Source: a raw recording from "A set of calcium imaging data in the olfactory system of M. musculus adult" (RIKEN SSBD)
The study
In vivo two-photon GCaMP imaging of the adult mouse olfactory system (sensory neurons, their axon terminals, mitral/tufted cells), comparing activity during nasal airflow and during odors at several dilutions.

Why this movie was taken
It is one trial of a series with two odors (benzaldehyde, valeraldehyde) and periodic or continuous nasal airflow. Here: valeraldehyde 1:100, one artificial sniff per 0.6 s (odor, dilution and airflow inferred from labels; sniff period also from the series' signals). The tissue is olfactory bulb, mitral/tufted cells, inferred to be their dendrites in glomeruli; GCaMP variant not recorded. Both panels show the same 509 x 24 µm strip, 0.66 µm per pixel. Top: gray fluorescence, fixed contrast. Bottom: dF/F against the mean of 47-52 s: black no change, red +30%, yellow +80%, white +150% or more, blue -25%, cyan -50%; 4 µm blur, offset not subtracted. 207 frames, 0.106 s apart, each the mean of 3 scans, cover 47.0-68.8 s of a 76 s recording. Odor times were not recorded; onset near 54 s is inferred from sampled trials, offset unknown. No breathing trace; no motion or bleaching correction.

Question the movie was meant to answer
Does fluorescence along the strip change with the artificial sniffs or around the inferred odor time, and if so where, when and in which direction?

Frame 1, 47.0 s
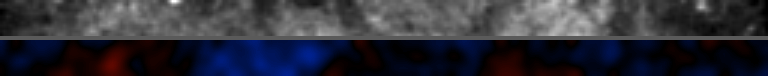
Mitral and tufted cells, the olfactory bulb's output neurons, are at rest before the odor here, under artificial sniffs alone, and their calcium already differs slightly from place to place. GCaMP fills what are probably their apical tufts: four brighter patches, each roughly 70-90 µm across and separated by darker gaps, fit neighbouring glomeruli, whose median diameter in young adult mice is about 78 µm [PMC12686850].

In the mouse, each glomerulus collects axons from sensory neurons expressing one odorant receptor. Their glutamate excites the tufts, while periglomerular and other interneurons restrain both the axon terminals and the tufts. GCaMP therefore reports calcium entry from synaptic input and from spikes spreading back into the dendrites. Airflow alone can drive this pathway, since many sensory neurons respond to mechanical stimulation as well as odor. The trial asks how valeraldehyde adds to a 0.6 s sniff rhythm, and whether each glomerulus is excited, suppressed or unchanged.

Now the second patch sits about 8% below its 47-52 s mean, while the first, third and fourth are within about 2% of theirs. This offset could reflect a different sniff phase, spontaneous activity, slow drift or small tissue movement, and one frame cannot separate them.

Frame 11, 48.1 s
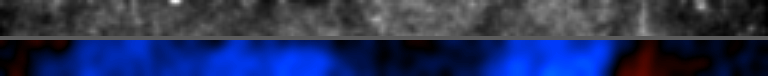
Before the inferred odor time, mitral/tufted tufts in three of the four patches are already following the artificial sniffs. Averaged over each patch, calcium peaks near 47.1 and 47.7 s, about 20-25% above the mean in the second and fourth but only 12% in the first, and sinks near 47.5 and 48.1 s to 20-25% and about 15% below it. The troughs lie about 0.6 s apart, one sniff period. The patches move nearly together, and the climb from trough to peak takes about 0.2 s.

Each air pulse probably activates mechanosensitive sensory neurons, whose glutamate release drives calcium entry into the tufts; extrusion, perhaps helped by glomerular inhibition, then restores the low level. The third patch changes by only about 5%, so its parent glomerulus probably receives little airflow drive, or balanced excitation and inhibition. Tissue labelled this evenly between two strongly swinging neighbours also argues that their swings are mostly calcium rather than a shift of the whole tissue.

Beside the last patch, a thin process stands out at each trough and fades at each peak. Sniff-timed inhibition or a small focus change could explain it; sideways tissue movement at the sniff rhythm is under 0.1 µm, too little to do so. Sniff phase now best explains the second patch's low start at 47.0 s.

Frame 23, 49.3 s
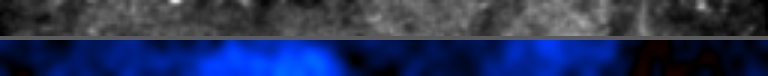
Mitral/tufted tufts complete two more sniff cycles. Calcium peaks together near 48.3 and 48.9 s, about 20-25% above the mean in the second and fourth patches and 15% in the first. It is near the mean 0.2 s later and low again by 48.7 and 49.3 s. Calcium therefore rises within about 0.2 s but takes about 0.4 s to fall, as expected if a brief burst of sensory input is followed by slower calcium extrusion and indicator decay. The shallower low in the first and fourth patches at 49.3 s may only reflect a slightly different sniff phase.

The third patch varies by only about 10%. It is high while its neighbours are low at 48.7 s, but slightly low alongside them at 49.3 s, so steady lateral inhibition is not shown.

The thin process is dimmest at 48.5 and 49.1 s, after the tufts peak, so its change is not strictly opposite to theirs. A delayed inhibition or a small sniff-locked focus change could each produce this lag.

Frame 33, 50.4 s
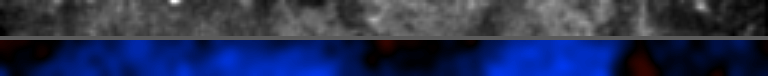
The mitral/tufted tufts are still locked to the artificial sniffs, with no sign yet of an added odor response. In the first, second and fourth patches calcium climbs from a low at 49.3 s to about 15-25% above the mean at 49.5 s, drops to about 15-25% below it at 49.9 s, then is 10-20% high again at 50.1-50.2 s. The shallower low at 50.4 s, half a second after the last one, is probably still falling. Neither peaks nor troughs drift steadily, so sensory drive and calcium clearance appear balanced from sniff to sniff.

The first patch swings least of the three, by about 14% either way against 23% in the others, perhaps because its airflow input is weaker. The third patch is near its mean while its neighbours peak (49.5, 50.1-50.2 s) and about 5% high as they fall (49.6-49.8 s). That fits a delayed weak response better than strict opposition, although a small focus change of this size cannot be excluded.

The thin process again dims after the tufts peak and recovers by 50.4 s, repeating its earlier lag.

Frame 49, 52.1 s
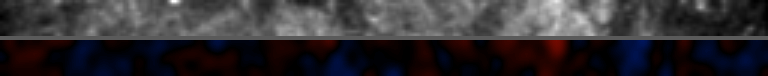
Mitral/tufted tufts in the first, second and fourth patches still follow the artificial sniffs, with no sustained odor response. Their calcium jumps from a low at 50.5 s to 13% above the mean in the first and over 20% in the others at 50.7 s, then falls slightly below it by 50.9 s. It peaks again at 51.3 s, is low at 51.6-51.8 s, peaks at 51.9-52.0 s and is near the mean at 52.1 s. This last uniform state fits a passing sniff phase rather than lost airflow drive.

The second patch climbs slightly later than the fourth: at 51.8 s it is still about 17% low, while the fourth has recovered from a 26% low at 51.7 s to 9%. The lag is small, only about 20 ms on average, less than one frame. Sensory input probably arrives, or clears, at slightly different times.

The third patch dips about 5% as its neighbours peak at 50.7 s and is 8% high at 50.9 s as they fall. Its weak swing thus trails theirs by about a quarter of a sniff rather than opposing it. Delayed input, sniff-timed inhibition or a small focus change could do this.

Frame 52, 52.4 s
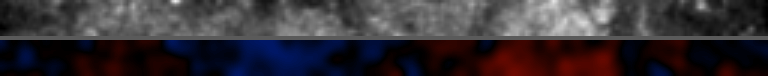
The mitral/tufted tufts finish one sniff's calcium decay and start the next rise, with the second patch starting slightly later. The near-mean state at 52.1 s was indeed a passing phase: calcium in the first, second and fourth patches falls at 52.2 s and bottoms out at 52.3 s, about 15-25% below the mean and 0.6 s after the last trough. By 52.4 s the fourth patch is about 8% above the mean and the first 2%, while the second is still roughly 5% low.

The fourth patch gains over 30% in a single frame of about 0.1 s, which fits a synchronous burst of sensory glutamate. The second patch's repeated small lag suggests slightly later receptor drive or stronger early inhibition.

The third patch is about 7% high at its neighbours' trough, then returns to the mean. Release from sniff-timed inhibition could explain this, but the neighbouring thin process stands out around then too, so a small focus change remains possible. No added odor response is visible.

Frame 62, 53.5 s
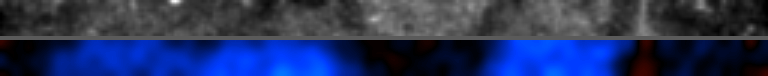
Mitral/tufted tufts complete two more artificial-sniff cycles without an added odor response. Calcium in the second and fourth patches is over 20% above the mean at 52.5 s and about 11% in the first. It falls about 10-25% below it by 52.9 s, rebounds at 53.1 s and is low again at 53.5 s. This last trough arrives on the 0.6 s schedule and is no deeper than earlier ones, so it is normal between-sniff clearance rather than odor suppression.

The second patch, still low at 52.4 s, catches up by 52.5 s and reaches about 23% at 53.1 s, as high as the fourth or slightly higher. That favours slightly later sensory input over weak receptor drive. Calcium takes about 0.2 s to fall from its peak to just below the mean and another 0.2 s to reach the trough.

The third patch weakly follows its neighbours at 52.9 and 53.1 s, so neither opposition nor sniff-timed inhibition is established for it. The thin process again stands out most between peaks.

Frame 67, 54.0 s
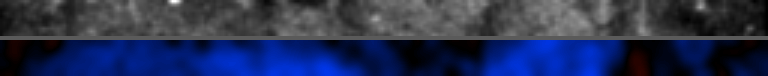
Mitral/tufted tufts go through one more artificial sniff, and even at the inferred odor time they show only the airflow rhythm. In the first, second and fourth patches, calcium climbs from the 53.5 s low to about 12-20% above the mean at 53.7-53.8 s, 0.6 s after the last peak. It is near the mean at 53.9 s and about 12-18% below it at 54.0 s. This peak is no larger than earlier ones, so valeraldehyde has either not reached the receptors or not yet recruited these glomeruli.

The second patch starts late again: at 53.6 s it is still about 17% low while the first and fourth are within 5% of the mean. This supports a consistent, small delay in its sensory input.

The third patch is about 5-8% low from 53.6 to 53.8 s. Its dip begins before its neighbours peak, as a small bright spot within it fades and then returns, so a slight sniff-locked focus change may contribute, although early inhibition remains possible.

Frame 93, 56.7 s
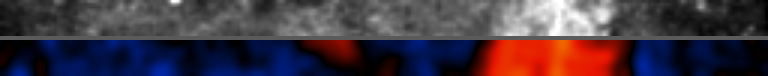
Valeraldehyde now probably reaches the receptors, and the mitral/tufted tufts stop behaving alike. The first sign is timing: at 54.7 s the second patch has already jumped about 17% above the mean while the fourth is still 13% below, reversing their order. By 54.9-55.0 s calcium reaches about 65-75% above the mean in the first patch and 38% in the fourth, while the second falls below it.

The first patch's surge lasts a single sniff. Its calcium is within 10% of the mean at 55.3-55.5 s and 17% below it by 55.8 s, perhaps through receptor adaptation or recruited inhibition. The fourth keeps swinging with each sniff from a raised level: peaks of 48% at 55.6 s and about 35% at 56.1 and 56.7 s, with lows of only 4-17% below the mean.

The second patch barely responds to one sniff, then sinks about 30% at 55.8 and 56.4 s, with brief returns to the mean between. Reduced sensory glutamate is as plausible as inhibition: in mouse glomeruli, suppressed mitral/tufted calcium usually accompanies suppressed glutamate input [PMC8059884].

The thin process and the dim tissue beyond the fourth patch drop about 10% and 4% and stay low. Within the fourth, a line about 7 µm wide, probably a dendrite, outlasts its surroundings late in each sniff from 55.7 s.

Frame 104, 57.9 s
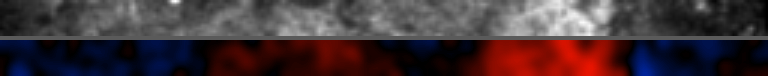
The fourth patch's mitral/tufted tufts are losing their extra peak height while their calcium still runs above its pre-odor range. Calcium falls from about 34% above the mean at 56.7 s to 12% below it at 57.0 s, rebounds to 31% at 57.4 s, then sinks to 14% below at 57.7 s before reaching about 22% at 57.9 s. The peaks are back to pre-odor size, but the lows remain only half as deep. Receptor adaptation or recruited inhibition could explain the decline.

The second patch gives short responses from a lowered level: about 30% below the mean at 57.0 and 57.6 s, with brief peaks near 10% above at 57.3 and 57.8 s. Each comes about 0.1 s before the fourth's, so odor has changed the order as well as the size. The first swings between about 4% and 20% below its mean, roughly half its former modulation, so its post-surge depression is lasting.

The fourth patch's dendrite-like process is 10-15% above its surroundings late in the sniff, at 56.8 and 57.5 s, but nearly disappears at 57.2 and 57.8 s. Slower calcium decay and a focus change both remain possible.

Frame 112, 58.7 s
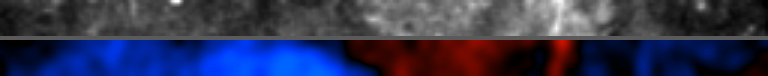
The second patch's mitral/tufted tufts still respond to each sniff, but the response is early, brief and followed by a deep low. Calcium falls from about 6% above the mean at 57.9 s to 29% below it by 58.2 s, rebounds to roughly 14% above at 58.4 s, and is low again by 58.7 s. The loss is therefore concentrated late in the sniff cycle.

This patch lagged the fourth before odor; now it falls first, at 58.0 and 58.6 s, and begins to recover first at 58.3 s. Rise and fall both come sooner, so the whole response is shifted and not merely cut short. Earlier, briefer sensory drive fits this well; faster recruited inhibition alone would explain the fall but not the earlier rise.

The fourth patch drops from 25% above to 14% below the mean, then peaks at 26% by 58.5 s, so its drive is steady across these two sniffs. Its dendrite-like process is about 12% above the surrounding tufts at 58.0 and 58.6-58.7 s. The first patch stays low, dipping weakly with the second, and the third rises about 10% late in the sniff, at 58.0-58.1 s, as the second falls.

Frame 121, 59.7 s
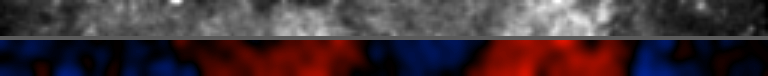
The mitral/tufted tufts keep a repeating sniff response in which the second patch's calcium both peaks and ends before the fourth's. In the second it is about 29% below the mean at 58.8 s, peaks about 12% above at 59.1 s, is already 17% low at 59.3 s, and peaks again at 59.6-59.7 s. The fourth, 15% low at 58.8 s, peaks at about 26% only at 59.2 s and is still 16% high at 59.3 s.

Because the second patch rises on every sniff, it still receives sensory drive. Its early rise and fall probably reflect an earlier, shorter input burst, perhaps with inhibition recruited within each sniff. The fourth patch's peaks are now airflow-sized, but its lows, about 15% below the mean, stay shallower than before odor, so some of its extra drive remains.

The first patch dips to about 20% low and returns near the mean at both peaks, so its depression is sniff-modulated. The dendrite-like process stands out at 59.3 s but not at 59.4 s, which favours a brief, sniff-locked signal or a focus change over persistent activity. The third patch changes by only a few percent, highest as its neighbours fall.

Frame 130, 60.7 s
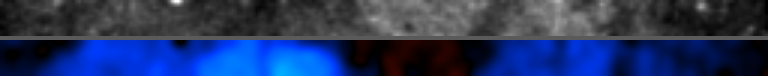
The second patch's mitral/tufted tufts keep their early, shortened sniff response. Calcium falls from about 11% above the mean at 59.7 s to 20% below it by 59.9 s and 27% at 60.0 s. It is already recovering at 60.1 s and peaks at about 17% at 60.2 s, when the fourth patch has reached only 7%. At 60.3 s the fourth peaks at 20% while the second is already falling, to 30% below the mean by 60.7 s. This repeat supports an advanced, brief sensory burst, perhaps with sniff-timed inhibition, rather than steady suppression.

The first patch, near the mean only at the peaks, sinks with the second to about 20% low. The fourth's peaks are now slightly below their pre-odor size, while its lows of 11-17% remain shallow. The third reaches about 10% above the mean at 60.4-60.5 s, as in several sniffs since 55.7 s, so its late rise is larger under odor than before. Weak delayed excitation or release from inhibition is possible.

The thin process and the dim tissue beyond the fourth patch stay about 10% and 5% low. The fourth's dendrite-like process again outlasts its surroundings at 60.4-60.5 s, then fades.

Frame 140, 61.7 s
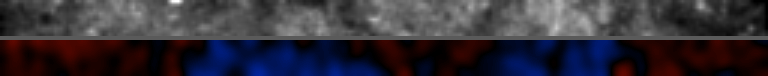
Odor drive probably ends here, because several mitral/tufted regions change together at 60.8-60.9 s. The first patch leaves its depression within one sniff, rising from 21% below the mean at 60.7 s to 15-19% above at 60.9-61.0 s, more than its usual airflow peak. The dim tissue beyond the fourth patch goes from about 5% low to 5% high, and the thin process regains its brightness.

The second patch instead misses this sniff. It only climbs from 30% to about 15% below the mean while the first and fourth are nearly 20% high, and then sinks to 33% below at 61.3 s, its deepest low so far. Lingering inhibition or briefly adapted receptors could block this one response. It is still 18% low at 61.4 s, then jumps to 19% above by 61.5 s and falls with the fourth by 61.7 s. Its full-sized peak, again following the fourth, suggests that odor-time input has gone.

The fourth reaches only 11% at 61.5 s, after 18% at 61.0 s. The third is about 12% high at 61.1 s, late in the sniff as before. The fourth's dendrite-like process stands out at 61.0 s, but far less at 61.5 s.

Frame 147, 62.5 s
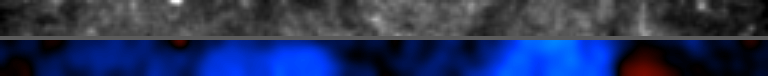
The second and fourth patches' mitral/tufted tufts have returned to their pre-odor order, with the fourth leading slightly and the second following, so the second patch's early shutoff is no longer evident. In the shared trough, the fourth is already recovering at 61.9 s, 16% low, while the second remains about 25% low. Both peak at 62.1 s, one sniff after the last peak. By 62.2 s the second is still about 10% above the mean and the fourth is back near it. Normal input timing returning once odor drive is gone would explain this, as would fading sniff-timed inhibition.

The fourth now responds from a lower level: it peaks at only about 10% and falls to 28% below the mean by 62.5 s, while the second peaks near 28%. Receptor adaptation or after-odor suppression could explain this.

The first patch peaks at about 22%, higher than before odor, so its depression has turned into a slight gain. The third is about 10% low with its neighbours at 61.8-61.9 s, so its weak swing does not keep one fixed relation to theirs.

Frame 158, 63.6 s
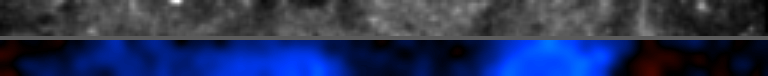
The fourth patch's mitral/tufted tufts have shifted to a lower calcium range while still following the sniffs, and the second and first keep full responses. The fourth reaches only about 8-10% above the mean at 62.7 and 63.3 s, between lows of 27-28% below it at 62.5, 63.1 and 63.6 s. The second climbs nearly 30% above each time, and the first about 20%, so neither weaker airflow nor uniform bleaching explains the change.

The depression follows this patch's odor elevation, so receptor adaptation or lingering inhibition of its glomerulus is plausible. A focus shift is less likely, because the thin process is near its mean at 63.1 s while the trough is just as deep. Slow drift is also unlikely as the whole cause, because the same lowering follows valeraldehyde in a repeat trial and under continuous airflow.

The fourth again falls before the second at 62.9 s, keeping the pre-odor order. The third stays about 5-10% low for most of this interval, lowest as its neighbours bottom out or begin to rise.

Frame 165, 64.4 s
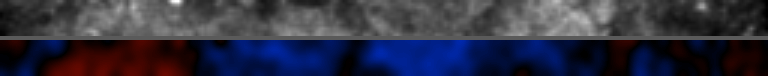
The mitral/tufted tufts complete another full artificial sniff and begin the next, with the fourth patch still working from a lowered calcium range. From the shared low at 63.6 s, calcium peaks at 63.9 s at about 20-25% above the mean in the first and second patches but only 8% in the fourth, then reaches at 64.3 s about 27% below it in the fourth and 21% in the second. The fourth's peak and trough match its last ones, so lingering inhibition or receptor adaptation remains as plausible as before.

The rise has a clear order. At 64.4 s the first patch is already about 7% above the mean, the fourth is 5% low and the second 9% low. The fourth had climbed by 63.7 s while the second had hardly moved, so the small pre-odor delay in the second's input persists.

The third stays 7-13% low through 64.4 s with little sniff modulation. Weak after-odor suppression or a small focus change could lower it.

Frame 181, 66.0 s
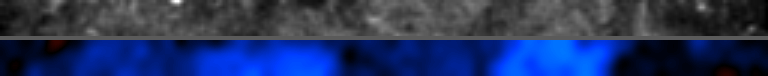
The mitral/tufted tufts keep following the artificial sniffs, with the second patch's calcium swinging through its full pre-odor range. It peaks at about 25% above the mean at 64.5 and 65.1 s and 26% at 65.7 s, with lows of 19-24% below at 64.9, 65.4 and 66.0 s. These peaks match those before odor, so neither inhibition nor shortened input limits it visibly now.

The fourth patch recovers only in part. It reaches about 17% above the mean at 65.6-65.7 s, its best in several sniffs, but sinks 23-29% below at 64.9, 65.4 and 66.0 s. Lingering depression could keep its range low. It still leads the second, falling first at 64.7 s and recovering further by 65.5 s.

The third patch returns close to its mean at 64.7 s and slightly above it at 65.2 s, but is 11-13% low at 64.8 and 65.4 s, as its neighbours approach their lows. The thin process stands out at 65.3-65.5 s, so a slight sniff-locked focus change may add to these small swings.

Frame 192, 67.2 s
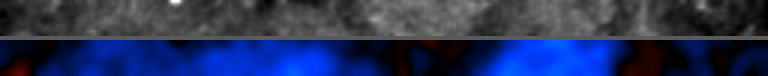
The mitral/tufted tufts complete two more artificial sniffs, with the second patch close to its pre-odor behaviour and the fourth still depressed. At 66.3 s calcium is about 27% above the mean in the second, 19% in the first and only 13% in the fourth. By 66.7 s the second and fourth are 22-24% below it. They then rise nearly together and peak at 66.9 s, at about 26% in the second, 18% in the first and 11% in the fourth, before reaching the next low at 67.2 s. Sensory drive is thus steady from sniff to sniff.

The fourth is already about 10% low at 66.5 s while the second is at its mean, so its calcium again falls first. Its lowered peaks fit lingering inhibition or receptor adaptation.

The third patch stays within about 7% of its mean, highest at 66.8 s and lowest near 67.1 s. The thin process stands out at 66.6-66.8 s, so a small sniff-locked focus change remains possible.

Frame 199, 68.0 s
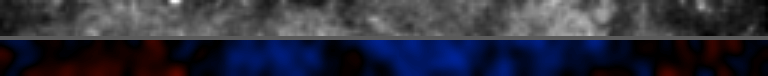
The mitral/tufted tufts complete another artificial sniff and start the next, with the second patch fully responsive and the fourth still shifted low. From the low at 67.2 s, calcium in the first and fourth patches is already recovering at 67.3 s, within 3-8% of the mean, while the second stays about 17% below it, repeating its small pre-odor delay. By 67.4-67.5 s the second reaches about 22% above, against 17% in the first and 12% in the fourth.

The fourth falls first again, already 7% low at 67.6 s, and sinks about 28% below the mean by 67.8 s, so its depression persists. The second drops from 22% above to 14% below the mean over 0.2 s and to 23% below by 0.3 s. That is the same fall it shows on every sniff, so calcium clearance can account for it without added movement.

At 68.0 s the first patch leads the next rise, just above its mean, while the third is about 9% low.

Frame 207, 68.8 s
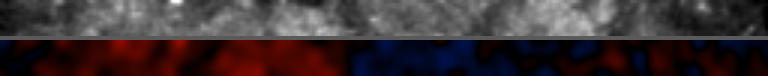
The mitral/tufted tufts end the movie still locked to the artificial sniffs, with the second patch fully responsive and the fourth shifted low. At 68.1 and 68.7 s, one sniff apart, calcium peaks about 25% above the mean in the second, 15% in the first and only 8% in the fourth. Between peaks, the second and fourth sink about 25% below it.

The fourth again falls first, at 68.3 and 68.8 s. Its lowered range has now lasted about seven seconds, so receptor adaptation or inhibition would have to be long-lasting. The same change follows valeraldehyde in a repeat trial, which makes an after-effect of the odor more likely than chance drift.

The second swings from about 23% below to 25% above the mean in 0.2 s, its usual rise. The third is about 6% high at 68.4 s, as its neighbours fall, and 8% low at 68.7 s, when they peak. The thin process also stands out around 68.3-68.4 s. A slight sniff-locked focus change may add to such small swings, and inhibition of the third glomerulus remains unproven.

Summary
Sensory axons excite the apical tufts of mitral/tufted cells within each glomerulus, and local interneurons limit that drive; GCaMP reports the resulting calcium. Four patches, probably neighbouring glomeruli, behaved differently. From 47 to 54 s the first, second and fourth followed each 0.6 s sniff, swinging about 14% either side of the mean in the first and 23% in the others. The second lagged by only about 20 ms. The third changed by about 5%, a quarter of a sniff late.

From 54.7 s, probably as valeraldehyde arrived, the second responded before the fourth, reversing their order. The first surged to about 75% for one sniff, then stayed low until 60.8 s. The fourth rose to 48% at 55.6 s; its peaks were raised until about 57.4 s and its lows stayed shallow until about 60.5 s. The second gave early, brief responses with lows near 30%. At 60.8-60.9 s the first recovered abruptly, and the second missed one sniff before a full response at 61.5 s. The fourth then kept a lowered range to the end, while the first ran slightly high.

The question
Yes for the sniffs. The first, second and fourth patches rise and fall every 0.6 s before, during and after the inferred odor. In a continuous-airflow trial of the same strip this rhythm is absent before odor, so the air pulses drive it. Sideways movement at the sniff rhythm is under 0.1 µm, and the third patch hardly swings, so most of the change is probably calcium. A small focus change may add to the third patch's and thin process's weak signals.

Around the odor, calcium increases in the first (55.0 s, briefly) and fourth (mean up about 14%, later 5%, with unchanged swing size), and decreases on average in the second and, after its surge, in the first. The thin process and dim tissue beyond the fourth patch fall about 10% and 4% until 60.8 s. The third's late rise grows only to about 10%. A repeat trial shows the same changes at the same times, which supports an odor lasting about 6 s, though no odor times or no-odor trial confirm it.

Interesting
1. Odor changed timing as well as size. The second patch's sniff response came about 55-75 ms earlier and the fourth's about 50 ms later, so a 20 ms lag became a 90 ms lead. I am confident of the shift, which the repeat trial shares, and less of its cause: earlier sensory input, inhibition recruited within each sniff, or both. Under continuous airflow valeraldehyde raises calcium in the second patch, so that glomerulus does receive odor excitation. Faster imaging of sensory terminals and tufts, with GABA receptors blocked, could separate these.

2. After odor, the fourth patch worked from a lowered range for about seven seconds while the second recovered. The repeat and continuous-airflow trials show it too, so chance drift is unlikely. Receptor adaptation and lingering inhibition remain open; glutamate imaging in the same glomerulus would test them, since suppressed mitral/tufted calcium usually follows suppressed glutamate input [PMC8059884].

3. A dendrite-like process crossing the fourth patch outlasted its surroundings by 10-15% late in the sniff during odor, as at 58.7 s, but not before. The repeat trial shows it again. One cell may differ in input or calcium clearance; confidence is moderate for the signal, low for its cause. Sparse labelling, following the process to its soma, would help.

